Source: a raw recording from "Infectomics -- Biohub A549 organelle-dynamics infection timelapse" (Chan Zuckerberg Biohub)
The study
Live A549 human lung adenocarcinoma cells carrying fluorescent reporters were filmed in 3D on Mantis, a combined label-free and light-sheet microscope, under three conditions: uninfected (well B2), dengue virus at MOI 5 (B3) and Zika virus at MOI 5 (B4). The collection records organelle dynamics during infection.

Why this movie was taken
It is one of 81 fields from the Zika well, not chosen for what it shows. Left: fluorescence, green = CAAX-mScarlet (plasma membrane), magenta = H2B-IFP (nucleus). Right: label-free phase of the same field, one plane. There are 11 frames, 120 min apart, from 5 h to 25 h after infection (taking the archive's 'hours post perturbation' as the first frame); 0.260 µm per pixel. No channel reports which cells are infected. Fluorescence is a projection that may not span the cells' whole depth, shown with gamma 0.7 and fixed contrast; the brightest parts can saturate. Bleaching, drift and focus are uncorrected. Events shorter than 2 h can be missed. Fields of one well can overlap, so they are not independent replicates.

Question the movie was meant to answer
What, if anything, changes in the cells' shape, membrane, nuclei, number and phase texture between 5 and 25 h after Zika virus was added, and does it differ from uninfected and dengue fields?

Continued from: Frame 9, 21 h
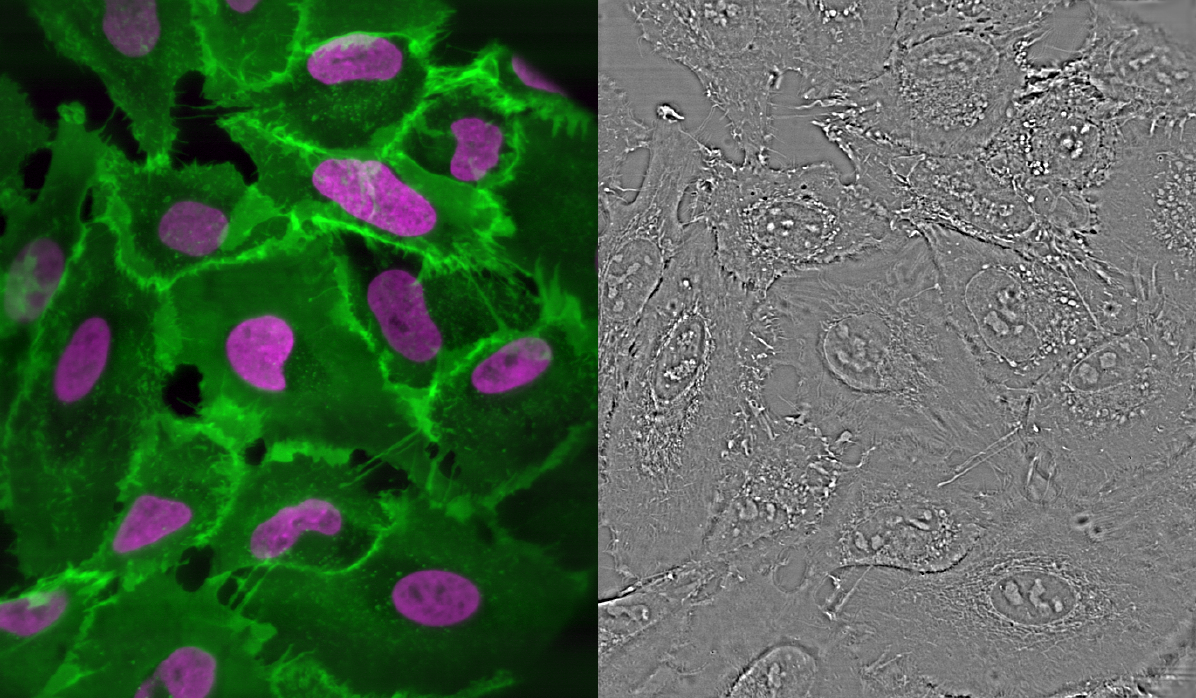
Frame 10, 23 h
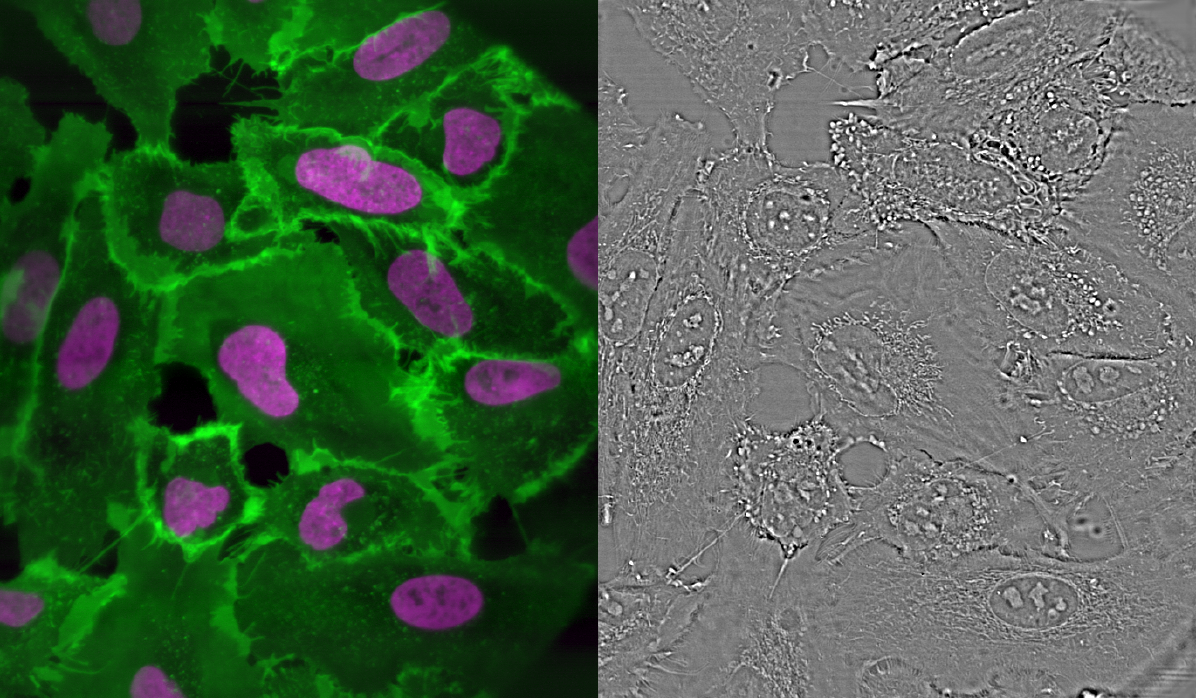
The cell with the wedge-shaped nucleus, one of the probable daughters, has contracted sharply: its margin has drawn into a small, spiky polygon, its cytoplasm is coarsely granular in phase, and its nucleus has become irregularly lobed. Long fibres still tether it to its old footprint, and the holes on either side have grown to roughly 200 and 100 µm², which fits actomyosin pulling in a detaching edge. Early stress is possible, but nucleoli persist and its chromatin is not condensed as in mitosis or apoptosis.

Beside the upper open space, the cell with the elongated nucleus is also drawing in. The margin facing the space has become a blunt, fringed edge packed with refractile granules, so contraction is not confined to one spot.

The neighbouring nucleus, waisted at 21 h, has folded into a deep C around granular cytoplasm; traction from the contracting daughter may contribute. The central nucleus has lengthened again and remains indented on the side facing the CAAX-mScarlet puncta and fringed, possibly mitochondrial texture. Persistence keeps a Zika compartment possible, but a centrosome–Golgi region needs no virus.

The lobed nucleus above has lost its double notch, although its cytoplasm is still granular. I see no clear death.

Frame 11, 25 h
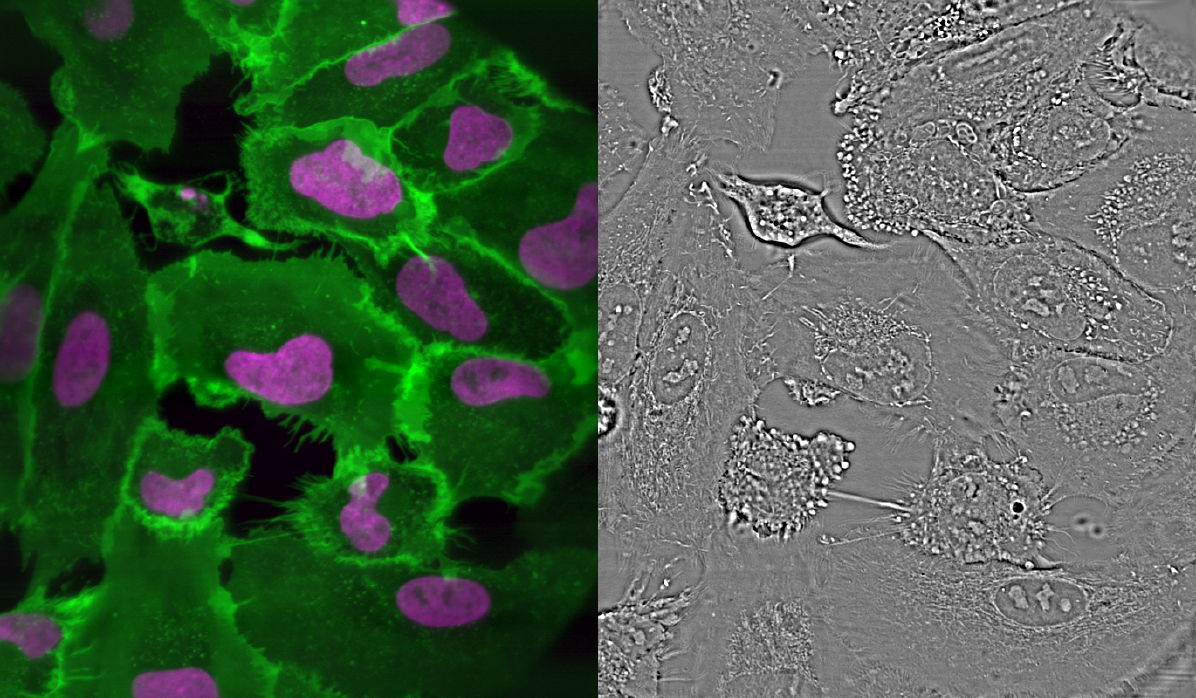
The smaller neighbour beside the upper open space has probably died, the first convincing death here. At 23 h it was spread, with a smooth nucleus and clear nucleoli; now its body is a shrunken, refractile spindle hanging from thick tethers, and its H2B signal is reduced to a few small, compact bodies. That fits apoptosis, with chromatin condensing and adhesions failing within two hours. Infection could be the cause, but in other work wild-type A549 sheets infected with Zika at low dose were not lost within six days (PMC7349056), and a single death could be spontaneous or light-induced.

Next to it, the cell with the elongated nucleus has contracted into a polygon rimmed with refractile granules, and its nucleus has shortened from about 34 to 29 µm as tension fell. Below, the two other contracting cells have pulled apart, merging the holes between them into one of roughly 620 µm² crossed by a taut tether. One nucleus is now a crescent around granular cytoplasm; the other is pinched into two lobes. The central nucleus has turned, and its notch still faces CAAX-mScarlet puncta and fringed phase texture. Late contraction, coarse granularity and death together suggest a sheet under stress, but nothing here shows which cells are infected.

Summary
These A549 cells formed a loose, motile sheet, held by contacts between neighbours and reshaped by lamellae that push edges forward and contractile cortex that pulls them back. From 5 to 15 h, these forces mostly balanced. Two small cells respread by 7 h, and a probable division left two rounded daughters at 9 h that were flattening by 11 h. From 9 to 17 h, one cell crawled between its neighbours by up to about 29 µm in two hours, trailing retraction fibres and, from 15 h, opening a gap. Nuclei narrowed, waisted and folded, often reversibly, as expected when cytoskeletal load reaches chromatin.

From about 19 h the balance tipped towards retraction. Holes below the central cell grew from roughly 20 µm² at 17 h to one of about 620 µm² at 25 h. Three cells, one of them a probable daughter, drew into spiky, coarsely granular bodies, and the small cell beside the upper space probably died between 23 and 25 h. Virus entry, replication and release were not visible.

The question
Partly answered. Cell outlines became more retracted and gapped after 19 h, and strongly refractile phase texture rose from 1–3% of this field to about 11% at 25 h. A second field of the Zika well rose from about 3% to 14% and a dengue field from about 1–2% to 16%, each with several shrunken, refractile bodies like dying cells. Three uninfected fields stayed at about 1–6%, with no clear apoptosis. Late retraction, granularity and death therefore track virus-treated wells here, without separating Zika from dengue. Few fields, different starting densities and single wells keep this tentative, and no marker shows which cells are infected.

Living nuclei fell here from about 19 to 16. Two sparser uninfected fields gained nuclei and closed space, one with mitotic figures at 17 h, while a crowded one stayed near 20. Density, migration and proliferation could all contribute. Indented and lobed nuclei do not discriminate: they occur in uninfected fields and were here at 5 h. H2B dimmed in uninfected fields as well, as bleaching would produce. CAAX-mScarlet followed ruffling and retraction, without a distinctive infection pattern.

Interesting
A pocket persists beside the central nucleus. The fringed cytoplasm was on that side from about 11 h, before the nucleus folded at 19 h, and the indentation then varied without disappearing. It could be an ordinary centrosome–Golgi region or a Zika compartment, which in other work forms around the same organelles (PMC8699624; PMC13288479). Golgi or pericentrin staining alone would therefore not separate them; NS3 or double-stranded RNA staining, compared with uninfected cells, would.

Three cells contracted late, becoming granular, two of them neighbours joined by a tether. Contraction is clear; a shared cause is uncertain. They may have lost anchors as holes opened, or be infected. A granular, compact cell group in an uninfected field was present at 5 h and persisted without obvious death, so granularity alone is not a sign of infection. A viral reporter, focal-adhesion imaging and ROCK inhibition would test this.

The cell that probably died had bordered a gap since 15 h, but that gap narrowed by 21 h before reopening, and the cell stayed spread with normal nucleoli until 23 h. A link between lost contacts and death is therefore weak. A caspase-3/7 reporter with viral staining, faster imaging and uninfected cells at comparable edges would help, with unilluminated wells to assess light damage.

